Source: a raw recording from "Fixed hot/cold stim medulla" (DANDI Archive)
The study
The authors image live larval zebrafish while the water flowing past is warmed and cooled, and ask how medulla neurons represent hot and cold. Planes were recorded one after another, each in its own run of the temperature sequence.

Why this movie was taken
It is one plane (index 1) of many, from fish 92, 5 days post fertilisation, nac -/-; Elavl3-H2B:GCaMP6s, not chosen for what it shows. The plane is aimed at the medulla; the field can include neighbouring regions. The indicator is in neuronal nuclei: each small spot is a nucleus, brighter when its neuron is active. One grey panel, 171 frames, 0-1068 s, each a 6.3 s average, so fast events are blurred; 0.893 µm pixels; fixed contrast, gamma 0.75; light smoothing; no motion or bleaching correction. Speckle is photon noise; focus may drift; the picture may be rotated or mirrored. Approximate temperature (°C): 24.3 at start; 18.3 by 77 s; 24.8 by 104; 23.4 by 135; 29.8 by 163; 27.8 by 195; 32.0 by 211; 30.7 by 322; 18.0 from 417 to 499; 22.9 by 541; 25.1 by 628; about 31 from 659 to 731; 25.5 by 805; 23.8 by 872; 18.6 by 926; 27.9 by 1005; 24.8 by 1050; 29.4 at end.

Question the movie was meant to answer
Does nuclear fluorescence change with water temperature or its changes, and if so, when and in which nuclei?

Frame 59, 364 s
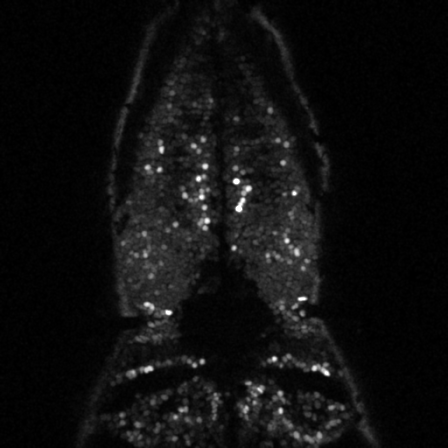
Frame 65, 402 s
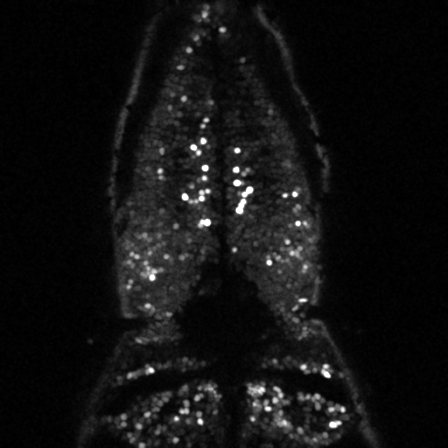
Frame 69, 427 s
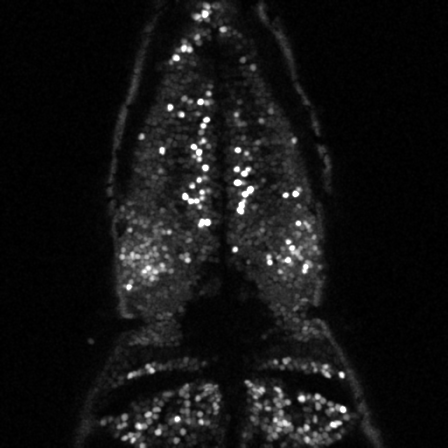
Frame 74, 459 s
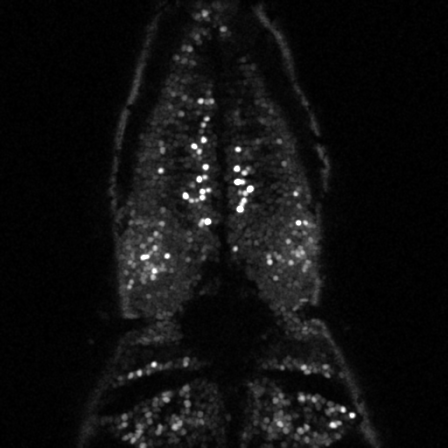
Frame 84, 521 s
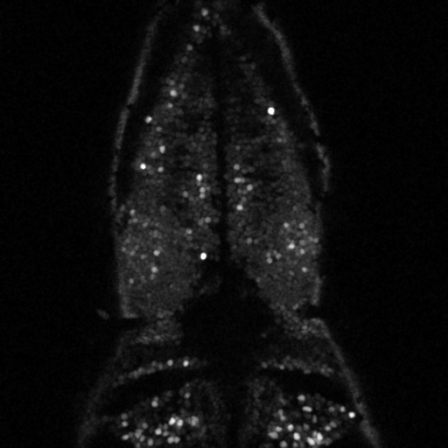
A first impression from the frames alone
Corner neurons respond to cooling from heat, not to cooling from neutral. Seen: both groups light as water leaves about 31 °C (from 333 s, and very strongly at 792-817 s near 26 °C) and then fade. They stay dim, though still visible, during the fast cooling from about 24 to 18.6 °C at 872-926 s. The stronger surge came on the slower of the two ramps from heat, which argues against a simple cooling-rate code. Inference: a history-dependent signal such as relief from heat, a change-detector tuned to the 31-25 °C range, or cerebellar granule cells carrying a prediction-error or motor-state signal. A depth shift may exaggerate the 798 s surge.

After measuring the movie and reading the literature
Paired corner clusters fire on cooling from warm
In one young zebrafish, two matching clumps of nerve cells at a corner of the hindbrain lit up strongly in 3 of 3 imaged planes when water was cooled from 31 to 18 °C, and far less when it was cooled from 24 to 18 °C at a similar speed; whether earlier warmth, the size of the drop or the fish's own movements is the cause is untested.

What cannot be tested comes first: there is no tail recording, no cell label, no repeated ramp of equal size from hot and neutral, and no second fish with this region in view. Cause and cell type are therefore inference.

Two mirror-image groups of packed nuclei sit at the notch between hindbrain and the structure in front, probably tectum. In the main movie they light together (r = 0.96) during cooling from 31 to 18 °C and, more strongly, during the slower fall from 31 to 25.5 °C. On two falls from about 24 to 18 °C mean peaks are only 0.34 and 0.38, against 1.97 and 3.23. The observation is confirmed, with a limit: 11 of 21 nuclei stay below 0.5 on both neutral ramps; 4 and 1 of 21 exceed 1. Small signals of similar or larger size than on neutral cooling also occur during warming and heat.

Focus shifts with temperature, but in plane 1 the same nuclei remain identifiable at matched cold temperatures and stay dim. The field is a single plane, and 6.3 s averaging cannot create a response on one ramp only.

The 31->18 response repeats in 2 of 2 further planes of this fish (5.14 and 3.81, neutral 0.21-0.41). In plane 3, however, 26 and 25 of 47 nuclei exceed 1 on the neutral ramps, although the median response is about nine times larger on 31->18. The strong 31->25.5 surge repeats in 0 of 2: a brief 0.73 blip and nothing above threshold.

Neutral a and 31->18 have close rates (0.122 and 0.134 °C/s) and the same end temperature, so simple rate and cold level fit badly. Drop size is not excluded: 13 °C against about 6. A thresholded fall below recent temperature fits planes 2 and 3 (r = 0.90, 0.93), but in-sample, and it fails in plane 1 (0.53), whose surge after 5.5 °C is what relief would predict. Relief, in turn, predicts a response that 2 of 2 other planes lack, and cooling from 28 °C is silent in 3 of 3.

Medial cells at the tectal edge fire with the corners; they may be torus longitudinalis (inference), where mixed temperature-and-swim neurons are among those reported. Peaks at 377, 390 and 427 s fit a temperature-provoked, internally timed event, but depth differences could also explain them.

Nearest opened paper is PMC10310322; the paired corner group and hot-versus-neutral contrast remain new relative to the passages read. Two likely relevant papers could not be opened. The decisive test is equal falls from hot and neutral, with tail recording and cerebellar labels, in several fish.

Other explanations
(1) Relief from heat / heat-history gate. For: in plane 1, 21 of 21 nuclei answer the 5.5 °C fall from heat more than either similar-sized neutral fall; small plane 2 blip at 27.8 °C. Against: the same nucleus comparison gives 21 of 33 in plane 2 and only 12 of 47 in plane 3; no strong surge in 2 of 2 other planes; 28->25 silent in 3 of 3; rate x recent heat fits r = 0.55, 0.61, 0.34, barely better than the drop model in plane 1 and worse in 2 and 3. About 20%. (2) Swimming, struggle or arousal alone. For: brief, bilateral, co-active with medial cells, shifting peak times. Against: occurs in the 31->18 ramp in 3 of 3 planes. Untested without tail data. About 22%. (3) Fixed 31-25 °C detector. Against: planes 2 and 3 peak at 21 and 18 °C and give 0 of 2 strong surges on 31->25. About 3%. (4) Focus/depth artefact as main cause. Against: several-fold rise, both sides together, nuclei still identifiable at matched cold temperatures in plane 1. For: position follows temperature; plane 3 corner patterns match poorly between hot and cold windows (0.11-0.30), so amplitudes there are insecure. About 5%. (5) Cerebellar granule cell identity: an anatomical guess, not tested and not exclusive of the others. Remainder: other causes.

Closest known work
Nearest opened: PMC10310322 (MINE, eLife 2023; passages only), larval zebrafish brain-wide temperature coding. Same: cells for slow cooling (cluster 4, forebrain), for cold level (cluster 12, hind- and midbrain), and mixed temperature-plus-swim cells enriched in, among others, torus longitudinalis. Left as new: a compact paired corner group with a strong response to cooling from heat and a weak one to neutral cooling; not in the passages read. PMC12151342 (PLoS Comput Biol 2025; passages): mixed-selectivity neurons combine temperature and behaviour; no such group or ramp comparison in the passages read. PMC8788132 (torus longitudinalis; searched for cerebellar terms, no match): no bearing. PMC7299501 (Lin 2020) and PMC5985529 (Haesemeyer 2018): tried, not available; leads only. From memory, not tested: Lin used relief from heat as reward with cerebellar granule cell recordings, which could make a relief response a new case of a known kind.

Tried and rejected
Focus drift as full explanation: shift is real but nuclei stay in view at matched temperatures in plane 1; plane 3 insecure. Simple rate and cold-level codes. Screen for hot-start-only nuclei over whole fields: 22, 46 and 47 in planes 1-3, of which 9, 21 and 9 were in the corners, so 13, 25 and 38 lay elsewhere (some at the medial tectal edge); only 5, 4 and 1 in the three movies without the clusters. Thresholds arbitrary, so the class is enriched at the corners but not confined to them. Averaging/projection: single optical plane, no projection; 6.3 s averages hide swim-timed spikes and could merge short bursts, but cannot create a response on one ramp and not another. Fixed display limits and light saturation may clip peaks, which would understate them; contrast differs between movies, so only within-movie dF/F was compared. Whole recording used, not an excerpt. Corner regions were drawn by eye after seeing the events. A check gave no output and was rerun as a check.

